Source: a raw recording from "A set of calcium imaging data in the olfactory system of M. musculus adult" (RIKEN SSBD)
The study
The authors use in vivo two-photon GCaMP imaging to compare activity during nasal airflow with activity during odors at several dilutions, in sensory neuron cell bodies, their axon terminals in glomeruli, and mitral/tufted cells.

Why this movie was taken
It is one trial of many in that comparison; here the stimulus is an increase in nasal airflow (rates unknown), and a companion trial uses amyl acetate. The site is olfactory bulb glomeruli; that the signal comes from mitral/tufted cell dendrites is inferred. GCaMP variant and mouse line are not recorded. Artificial sniffing is applied, one cycle per 0.6 s (inferred). Both panels show the same 429 x 24 µm strip, 0.66 µm per pixel. Top: GCaMP fluorescence in gray. Bottom: dF/F against the mean of 36-41 s, 4 µm blur: black no change, red to yellow to white increases (+30, +80, +150%), blue to cyan decreases (-25, -50%). 265 frames, 0.106 s apart, each the mean of 3 scans, cover 36.0-63.9 s of a 70 s recording. Stimulus times are not recorded; onset near 43 s is only inferred from other trials, and the end is unknown. No motion or bleaching correction, so shifts or drift can mimic dF/F changes; detector offset is not subtracted. No glomerulus is labelled.

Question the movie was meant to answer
Does calcium signal in this strip change when nasal airflow is increased, and if so where, when and in which direction?

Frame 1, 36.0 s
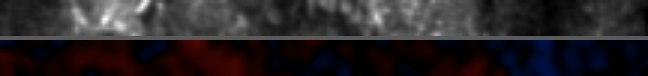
This strip crosses the glomerular layer of the olfactory bulb, where the axons of sensory neurons expressing the same odorant receptor converge and excite the apical dendritic tufts of mitral and tufted cells, while periglomerular and short-axon cells shape and inhibit that transfer. The GCaMP is probably in the mitral/tufted dendrites, so its fluorescence reports calcium entering through synaptic receptors and voltage-gated channels. Mouse glomeruli are typically 50-100 µm wide, so a 429 µm strip could cut through several. Brighter patches of neuropil with thread-like processes, separated by dimmer tissue, fit that layout, although resting brightness also depends on expression and focus.

In other work, many olfactory sensory neurons respond to mechanical pressure as well as odor, through the same cAMP cascade. Raising airflow therefore asks whether flow alone drives these circuits, and whether some glomeruli are excited and others suppressed.

For now the network is at baseline under artificial sniffing, well before the inferred onset. Calcium sits slightly above its baseline mean in the bright neuropil and slightly below it in a dim stretch near one end. These weak departures could be sniff-locked or spontaneous activity, but noise, drift or slight movement could equally produce them, so they are not evidence of a response.

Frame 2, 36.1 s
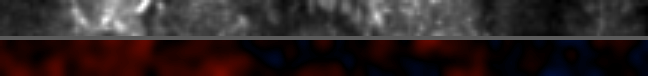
The network is still at baseline, and no glomerulus shows a clear response. Calcium signal rose a few percent across the whole of the brightest neuropil and its dim flank, and at that neuropil's border it went from slightly below its baseline mean to slightly above it, while the deficit in the dim stretch toward the other end weakened and broke up. That quick reversal suggests the deficit was a passing fluctuation, not sustained suppression of those dendrites.

One frame covers about a sixth of the artificial sniff cycle. A sniff-driven volley from sensory axons could begin to raise dendritic calcium within that time, but only a rise recurring about every 0.6 s would support sniff locking. Movement remains an alternative. The border patch that changed sign lies between a bright process and a dark gap, where a shift of a micrometre or less could mimic a calcium change, but the broader rise would need a slight change of focus, because the neuropil pattern stays essentially the same.

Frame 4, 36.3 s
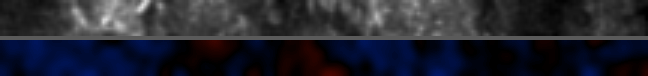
The network is still at baseline, and the calcium signal has swung back from its brief rise. Over about 0.2 s, the brightest neuropil and the dim tissue flanking it went from slightly above their baseline mean, through near zero, to slightly below it. The second bright patch also dipped, while parts of the tissue between them stayed slightly raised.

A falling phase like this could follow a sniff: sensory input wanes, dendritic calcium is buffered and pumped out, and the indicator releases its calcium. If so, the signal should rise again near 36.7 s. The dip is not evidence of inhibition, because it is shallow and measured against a mean that includes any sniff peaks.

Its breadth makes a small sideways shift at an edge, suggested earlier, a less complete explanation. Slight focal movement from breathing or pulse could dim bright and dim tissue together while leaving the processes in place, as seen here.

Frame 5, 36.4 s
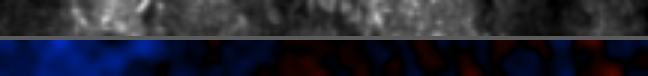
The network is still at baseline, but its two bright regions have parted. Calcium signal in the brightest neuropil and the dim tissue flanking it has fallen further below its baseline mean, to about -10%, a third step down in about 0.3 s, while the second bright patch has mostly returned to near zero, with small mixed departures.

A continuing fall fits sniff-evoked calcium being cleared from dendrites after input wanes. Glomeruli are known to differ in sniff phase and decay, so the second patch could already be turning upward while the first is still falling. That is a guess until both repeat on the 0.6 s cycle.

The drop is fractionally about as deep in the dim flank as in the bright neuropil, and slightly deepest at the border between them. That would be expected if the flank carries out-of-focus light from the same dendrites, or if both moved in focus together, so it does not single out one glomerulus as suppressed. The dip is no longer shared with the second patch, which weakens a uniform focal shift, but uneven tissue movement remains possible.

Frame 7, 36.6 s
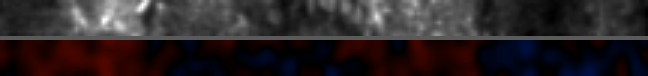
The network is still at baseline, but calcium signal has rebounded in both bright neuropil regions, close to when a sniff-locked rise was predicted. The brightest neuropil and its dim flank climbed from their low, through near zero, to slightly above the baseline mean in about 0.2 s. The second patch was already slightly raised one frame earlier, supporting the guess that it was turning upward first.

If this is sniff-driven, a fresh volley from sensory axons is probably releasing glutamate onto the tufts, and calcium is entering faster than it is cleared. The second patch's rise stops near its neuropil border, while the dim stretch beyond stays slightly low, as expected if separate glomeruli receive different input.

One rebound about 0.5 s after the last small rise is not yet a rhythm. Because the dim flank rebounds along with the bright neuropil, focal movement with breathing remains possible.

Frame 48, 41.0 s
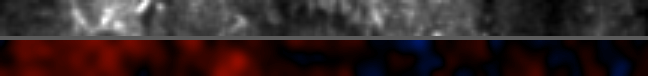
The network is still at baseline: over four seconds its resting cycle has neither grown nor faded clearly. In the latest cycle, calcium signal in the brightest neuropil and its dim flank fell below the baseline mean for about 0.2 s, then climbed back above it, with roughly 0.6 s between highs. The second bright patch fell and recovered about one frame earlier and is already waning, which strengthens the earlier guess that it leads.

Repeated sensory volleys, each followed by calcium clearance, could produce this cycle, with glomeruli differing in timing. Because the dim flank still cycles with the bright neuropil, breathing-linked focal movement remains possible, although the lag argues against one uniform shift.

A small process between the two regions sits higher than at 36.6 s and stayed near or above its mean through the dip. That may be local spontaneous activity or slow drift; the inferred airflow onset is still about 2 s away.

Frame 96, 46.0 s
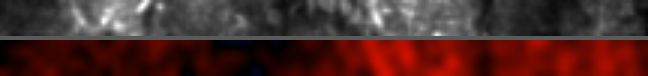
The glomerular network has left baseline, and its strongest response has already come and gone. Near 43.6 s calcium began to climb in the neuropil between the two bright regions, a patch roughly 65 µm wide, about the size of one glomerulus. By 43.9 s it averaged nearly +60%, with its small process near +100%. The second bright neuropil and the dim stretch beyond followed about 0.1 s later, and the first neuropil about 0.2 s later. The middle patch then fell below +20% within about a second and is now near +5%. The second neuropil peaked near +40% at 44.5 s and still pulses to about +25-30%, staying well above baseline at its low; the dim stretch has eased from about +30% to below +20%.

Stronger sensory volleys are probably reaching these tufts before calcium from the last sniff has cleared. The middle patch's brief response fits inputs that adapt quickly, or fast inhibition by periglomerular cells. The timing fits increased airflow acting on mechanosensitive sensory neurons, and airflow alone drives about half of sensory-axon glomeruli in other work (PMC13116878), but stimulus onset is only inferred and traces of odor could do the same.

The first neuropil keeps its sniff cycle on a mean raised to about +15%, so every glomerular patch here rose and none shows sustained suppression. The second patch still peaks about 0.1 s before the first; the dim stretch cycles roughly in opposition, so it cannot be called early or late. The stable neuropil pattern argues against sideways movement, though focal drift could contribute in the dim stretch.

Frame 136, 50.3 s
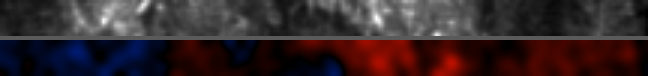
The glomerular response has partly subsided since 46.0 s, mostly through loss of its sustained component. The second bright neuropil still gains about as much calcium with each pulse, reaching nearly +20% across the patch and about +30% along its brightest process, but it now drains to about +5% between peaks and its cycle average has nearly halved. Sensory volleys probably still drive these tufts strongly, with less calcium carried from one cycle to the next. Sensory-neuron adaptation, or presynaptic inhibition of their axon terminals by periglomerular cells, could do this; so could the airflow ending, since its offset is unknown. In other work, odor habituation in mouse glomeruli came mainly from reduced peripheral input (PMC4585128), which favors adaptation but was measured over longer exposures.

The dim stretch beyond has also weakened by about half, to about +5-10%, and is lowest when the bright regions peak. Opposed phases could come from different inputs or from tissue tilting through focus. The middle patch, which responded most at onset, keeps only a small sniff-linked pulse.

The first bright neuropil is below its baseline mean only at its low; about 0.3 s earlier it was clearly raised. Its dips are deeper than at 46.0 s, but averaged over a cycle it is still slightly above baseline, so sustained suppression is not shown.

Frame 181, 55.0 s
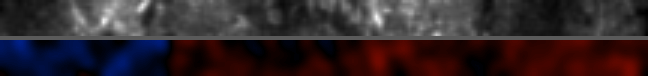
The glomerular response has weakened further since 50.3 s, but has not fully returned to baseline. The second bright neuropil still gets a pulse of calcium each cycle, now peaking near +14% across the patch and about +25% at its brightest, and it drains almost to baseline between peaks. The pulses have shrunk only slightly while the level beneath them has sunk, so sensory volleys probably still arrive each sniff with little carry-over, whether from adaptation, presynaptic inhibition or a change in the airflow.

The dim stretch beyond remains modestly raised, by about 5% on average, and is lowest when the bright regions peak. This residue could be lingering activity or focal drift.

The first neuropil still peaks about 0.1 s after the second and averages near baseline, so its deep low is again no sustained suppression. Its rise and fall are nearly symmetrical, which at this frame rate cannot separate calcium clearance from focal movement, although sideways movement at the sniff rate is too small to see. The small process between the regions keeps pulsing to about +15%, slightly more than a few seconds ago, so its activity is sniff-coupled and has not faded with the rest.

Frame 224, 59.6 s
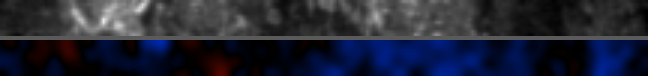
The glomerular response has ended, and most of the tissue that it excited now sits below its starting level. Between about 55.8 and 56.4 s the whole strip fell together: the second bright neuropil lost its large calcium pulse and the dim stretch went from raised to lowered. The first neuropil fell furthest, with its cycle average near -14% and lows near -20% around 57-58 s. Sensory drive to these tufts has probably dropped because the airflow ended, although its offset is unknown.

The second neuropil now stays about 5-10% below baseline throughout a sniff cycle, with only weak modulation. The first still falls and recovers each cycle, from about -15% to near baseline, so sniff-linked changes continue, and its low still comes about one frame after the second patch's.

The undershoot could reflect adapted sensory neurons or lingering inhibition by periglomerular cells. It does not scale with the preceding excitation, because the middle patch, which responded most at onset, is only about 3% low while the modestly excited first neuropil dipped most. That spread makes uniform bleaching a poor explanation. Focal or sideways drift remains possible, however: a narrow process in the dim stretch and the gap beside the first neuropil stay low at every phase. Suppression is therefore a candidate, not established.

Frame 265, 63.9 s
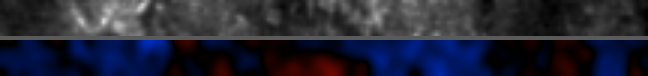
The glomerular network is settling back toward its resting, sniff-linked cycle. The second bright neuropil recovers to near baseline once per cycle instead of staying well below it throughout, although its cycle average is still about 6% low, and the dim stretch beyond is near or slightly above baseline for part of the cycle. Sensory input and its inhibition are probably rebalancing after the stronger drive, so the undershoot is at least partly transient, whether from adaptation, lingering inhibition or focal drift.

The first neuropil still falls to about -10 to -13%, rebounds slightly above baseline and wanes again, peaking about one frame after the second. The narrow process in the dim stretch briefly nears zero, but the gap beside the first neuropil stays low, where a lasting shift is likely: the tissue has crept sideways by about half a micrometre. Because that creep grew while the undershoot shrank, sideways drift alone does not explain the dip. The small rise in the dark gap between the bright regions appears only in the last frame, too brief to call a response.

Overall, the trial shows a reversible increase that differs by region, largest but briefest in the middle patch and longer in the second neuropil. It fits increased airflow, with no sustained suppression during the response; without recorded stimulus times, the cause remains inferred.

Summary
Sensory-neuron axons drive the dendritic tufts of mitral and tufted cells within glomeruli, and local interneurons regulate that drive. GCaMP, probably in these dendrites, reports the resulting calcium. From 36.0 to about 43.5 s, calcium fluctuated weakly at the 0.6 s artificial-sniff interval. Near 43.6 s the middle patch, between the two bright neuropils, rose first and most, averaging nearly +60% at 43.9 s with spots near +100%, then fell below +20% within about a second. The second neuropil and the dim stretch beyond followed about 0.1 s later, peaking near +40% (locally +50-55%) and +30% around 44.1-44.8 s. The first neuropil rose last and least, to a cycle average of about +15%. All then declined while the sniff rhythm persisted, as if repeated volleys were arriving with less carry-over. By 55.0 s the second neuropil and dim stretch were still about 5-8% raised on average. Between about 55.8 and 56.4 s every region dropped together, most of them to below baseline, lowest at about 57-58.5 s and partly recovered by 63.9 s. That sharp, shared ending fits withdrawal of the drive better than gradual adaptation.

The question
Partly answered. Calcium signal clearly increases from about 43.6 to 56 s, in every glomerular patch but with different sizes and time courses: large and brief in the middle patch, moderate and longer in the second neuropil and dim stretch, small in the first neuropil. A decrease follows the response, still partly present at 63.9 s, but drift could contribute, and no region is suppressed while the response lasts. The companion amyl acetate trial of the same strip looks different: the second neuropil rises far more (about +85% at first), the middle patch stays near or slightly below baseline, and the first neuropil is held about 20-25% below baseline. So the airflow pattern is not simply a weak copy of that odor response, and a common movement artifact would not produce both. This is one trial of each, however. The onset matches the inferred airflow onset, yet without recorded stimulus times or a no-stimulus control, the movie cannot prove that airflow caused the rise or exclude some other stray odor.

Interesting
1. The middle patch responds first, most strongly and most briefly, while its neighbor keeps pulsing for 12 s. Quickly adapting sensory inputs, or stronger local inhibition in that glomerulus, could do this. The difference is clear, its mechanism unknown. Imaging sensory-axon calcium and glutamate release, with and without GABA-B blockade, could separate these.

2. The response ends in an undershoot that weakens over several seconds. It could reflect adapted sensory neurons or lingering periglomerular inhibition. It is deepest in the weakly excited first neuropil and slight in the strongly excited middle patch, so it does not simply follow prior excitation. I am confident of the dip but unsure it is neural, because slight lowering already appears in the second neuropil before 43.6 s and focal drift is possible; sideways drift alone is unlikely, since it kept growing as the dip shrank. Motion-corrected repeats with a calcium-insensitive reference, plus longer recovery, would test it.

3. The second neuropil peaks about 0.1 s before the first in each sniff cycle, before, during and after the response, and leads it in the companion trial too. Their inputs may differ in latency or sniff phase. Confidence is moderate: the lag is repeatable but only about one frame, and breathing could tilt tissue. Faster imaging aligned to recorded sniffs, at varied sniff rates, would test it.

